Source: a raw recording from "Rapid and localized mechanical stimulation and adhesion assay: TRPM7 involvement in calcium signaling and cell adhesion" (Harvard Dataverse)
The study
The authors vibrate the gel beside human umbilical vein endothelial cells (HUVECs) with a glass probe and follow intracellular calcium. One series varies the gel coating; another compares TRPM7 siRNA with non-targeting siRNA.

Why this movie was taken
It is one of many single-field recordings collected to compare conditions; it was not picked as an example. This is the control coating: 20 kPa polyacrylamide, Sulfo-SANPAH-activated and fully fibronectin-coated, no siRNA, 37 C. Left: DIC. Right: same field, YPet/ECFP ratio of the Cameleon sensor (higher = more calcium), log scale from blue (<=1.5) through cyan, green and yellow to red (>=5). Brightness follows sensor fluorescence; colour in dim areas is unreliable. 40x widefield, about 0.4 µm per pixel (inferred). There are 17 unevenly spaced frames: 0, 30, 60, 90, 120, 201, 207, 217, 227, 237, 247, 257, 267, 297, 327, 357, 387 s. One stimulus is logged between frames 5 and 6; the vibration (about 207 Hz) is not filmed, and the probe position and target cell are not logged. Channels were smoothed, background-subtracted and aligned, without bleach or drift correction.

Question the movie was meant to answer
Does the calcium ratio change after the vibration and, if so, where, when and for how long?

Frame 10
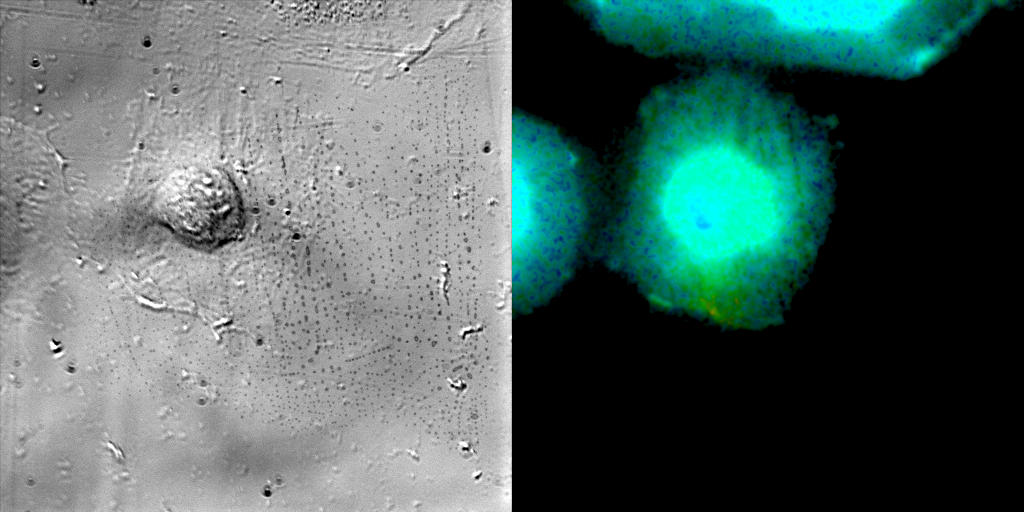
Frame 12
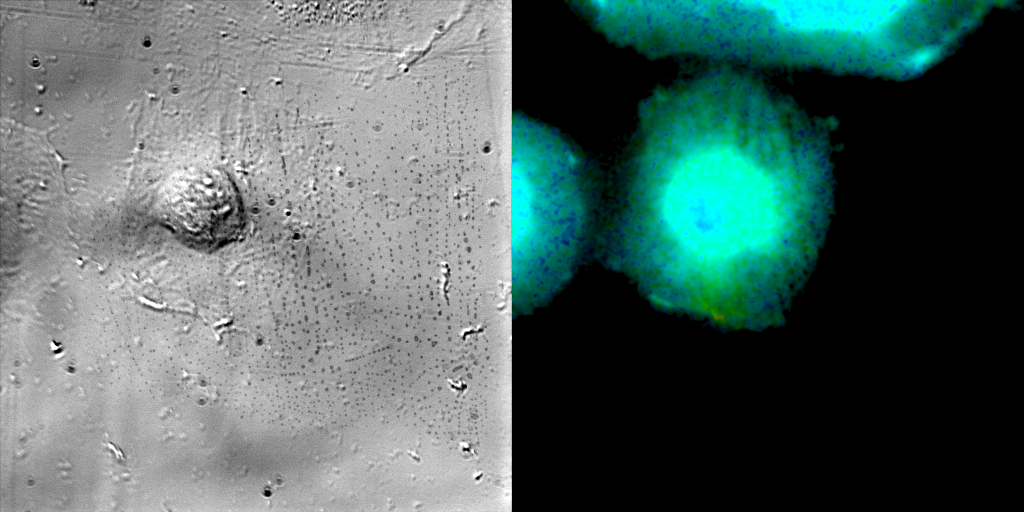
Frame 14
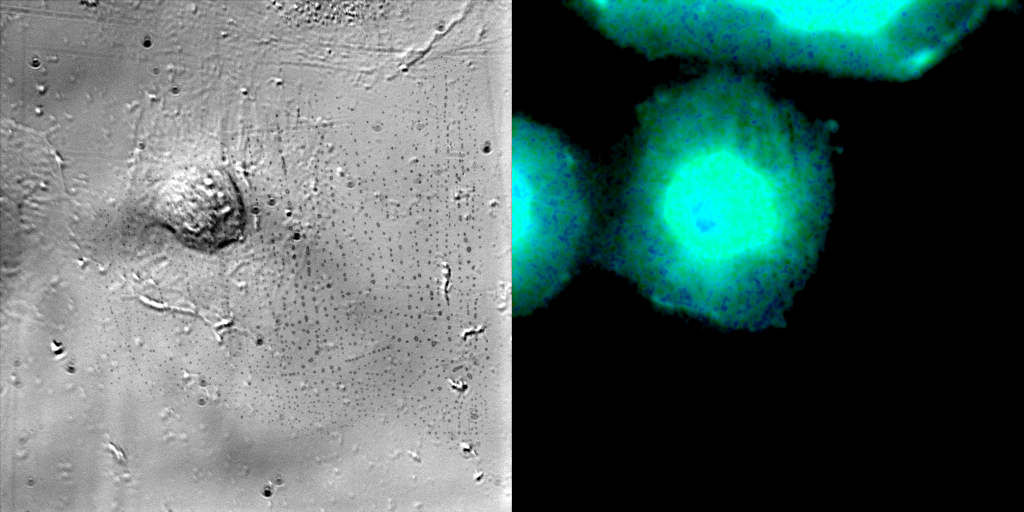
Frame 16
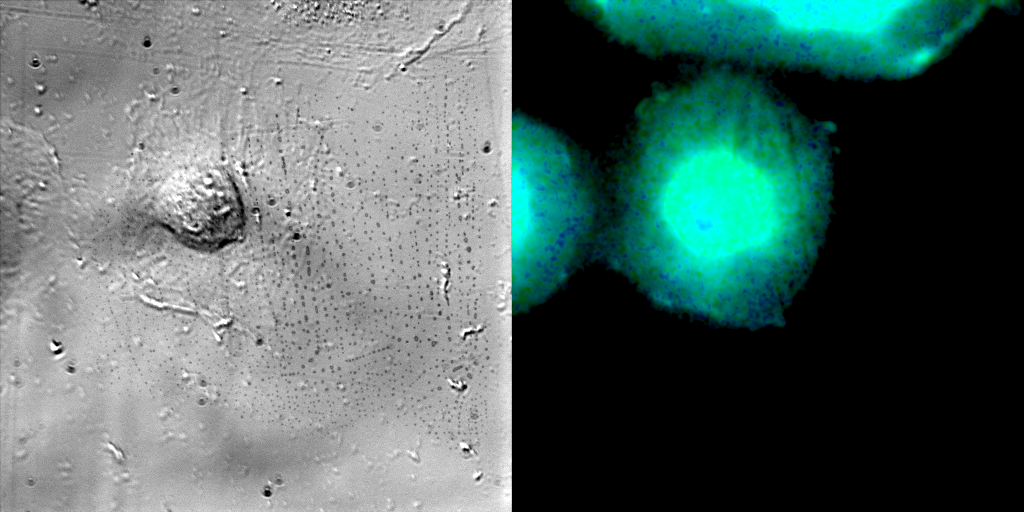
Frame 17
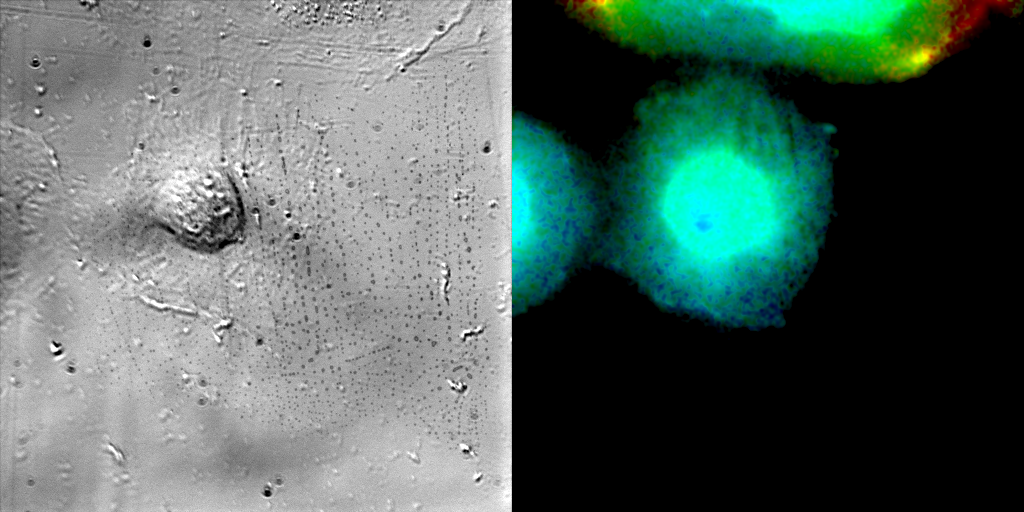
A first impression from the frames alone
Unstimulated late calcium rise that is high at both peripheral ends and low in the centre. Seen: at 357 s by the log the upper neighbour is at rest. At 387 s its margin reads about 4 at one visible end and about 5 at the other, falling to about 2.2-2.3 nearest the whole cell, while the thick centre stays near 2.1. The whole cell and side neighbour remain essentially at rest, so drift common to the field does not explain it. Inference: two high zones separated by a low one suggest either several peripheral entry sites active within 30 s or a wave from the unseen part of the cell arriving around both flanks. The cell did not respond in any frame from 201 to 357 s, so this could be spontaneous activity, a response delayed by minutes, a diffusible signal such as ATP, or an unlogged disturbance. If late events recur at similar delays in other recordings, they could be a second class of response missed by short observation windows. Only one frame shows it.

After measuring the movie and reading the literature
Late calcium flare in an untouched neighbouring cell
In one recording, a neighbour of the shaken blood-vessel cell stayed quiet for over two and a half minutes and then, in the final picture only, showed high calcium at both visible ends but not in its middle; one of five other recordings has a late, brief, one-ended flare, and the cause is untested.

The observation is real in the processed movie, but it is one cell in one frame, and its cause could not be tested: raw channels, sham recordings, later frames and the rest of the cell are all missing.

A large HUVEC lies partly inside the upper edge of the field, above the cell that responded to the vibration. For at least 156 s of post-stimulus imaging it stayed near a ratio of 2.1. In the last frame its left end read 3.45 and its right edge 4.03, while the thin margin facing the responding cell (2.19) and the thick centre (2.09) barely moved. The profile is smooth with one trough. On the left the rise grows outward and upward; on the right it grows outward only. So neither several peripheral sites nor one event in the unseen half is favoured.

Movement, channel misalignment and a uniform background error do not reproduce it. At equal brightness the ends rose 1.4x and 2.1x, the near margin 1.06x and the side cell not at all. Three measurements are less comfortable. The facing part of the whole cell rose 3-6% in that frame, from stray light or a weak real signal. The near margin brightened 7% without a FRET-like change. The implied fall in ECFP depends on how brightness was displayed, and under one display law the known stimulated response itself is not clearly reciprocal.

Among five other movies, one (27 April, NORMAL D1-C2) has a late isolated rise: one end of a cell without a large earlier response went 2.11, 3.09, 2.12 at 287, 317 and 347 s. One has a weak rebound at its stimulated end; three have none. Thus 2 of 6 movies contain an isolated late event and none of 30 baseline frames does. Because late observation was longer, both falling late has probability about 0.30 if the rate is constant. This does not show a delayed response, and it does not demonstrate spontaneous activity either.

A signal from the stimulated cell fits poorly, since the facing margin rose least. An unlogged disturbance off-field cannot be excluded. I judge sporadic activity most likely, at about 60%, mainly because isolated firing of HUVECs is described in mechanically stimulated networks (PMC3531288) and spontaneous endothelial events are reviewed (PMC10706333). The source paper scores a small region beside the probe, noticed no flickers at its slow rate, and mentions no late or neighbour event in the passages retrieved. What remains new is only the two-ended pattern, seen once.

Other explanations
1. Response to the vibration delayed by minutes (about 12%). For: 2 of 2 isolated events are late, 0 in baseline. Against: 4 of 6 movies have none, delays differ, rates not distinguishable; in stem cells a transient stretch did not sustain oscillations.
2. Signal from the stimulated cell (ATP or junctional; about 8%). Against: the margin facing it rose least (2.19) and the far ends most; it had recovered by 297 s. For: the two cells nearly touch, and the facing part of that cell rose 3-6% in the same frame; that weak rise falls off away from the upper cell, so it fits a weak signal in the opposite direction or stray widefield light, and these were not separated. A signal from unseen cells is not excluded.
3. Unlogged disturbance, such as a probe or medium movement near the neighbour off-field (about 12%). For: last frame. Against: no DIC jump or probe in view, one stimulus logged. Cannot be excluded.
4. Imaging or processing artefact (about 8%). Against: misalignment, drift and uniform background error fail. Remaining: raw channels unseen, reciprocity depends on the display law, a few percent of non-FRET change.

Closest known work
Nearest: PMC3531288 (passages opened). HUVEC networks under mechanical stimulation; 2 cells in one network peak alone and are called likely individual firing events. Same: HUVEC, mechanical experiment, isolated bystander firing. Differs: patterned networks, whole-cell dye signal. Left as new here: only the two-ended, low-middle pattern, in 1 cell and 1 frame.
PMC10706333 (review, passages opened): spontaneous local and wave-like endothelial events, local STIM1-linked signals at the HUVEC leading edge. Differs: many in native vessels; no probe.
PMC4421034 (review, passages opened): local calcium pulses at the front of migrating cells. Differs: small pulses, migration.
PMC4203723 (passages opened): same senior laboratory, 20 kPa gels, FRET sensor; spontaneous oscillations in stem cells. Differs: cell type, prolonged stretch.
PMC3203865 (passages opened): same group's earlier HUVEC vibration study; global and local responses of the stimulated cell. No late neighbour event in passages read.
PMC4422584 (source, opened): see above.

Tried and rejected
Channel misalignment, DIC jump and fluorescence drift and uniform background error do not explain the rise.
'All other cells flat' was narrowed: the facing part of the whole cell rose 3-6%.
'Both ends climb toward the unseen half' was dropped: true on the left only.
Late p99 rises in FN D1-C4, NORMAL D1-C7 and the end of NORMAL D1-C5 are retraction or dim-edge effects: gone when only pixels well inside the cell are used. That measure still finds the stimulated responses in 4 of 6 movies, the neighbour event (5,612 px) and the D1-C2 event (4,263 px). In D1-C2 it also finds 103 px at 257 s and 38 px at 407 s, too small to count. A patch at a debris-rich contact in D1-C2 rose during baseline (2.27->2.70) and was not counted as cytosolic.
The D1-C5 rebound (2.00->2.24) survives but is at the stimulated end. Searches for HUVEC spontaneous waves and caveolar edge origins found no direct match.

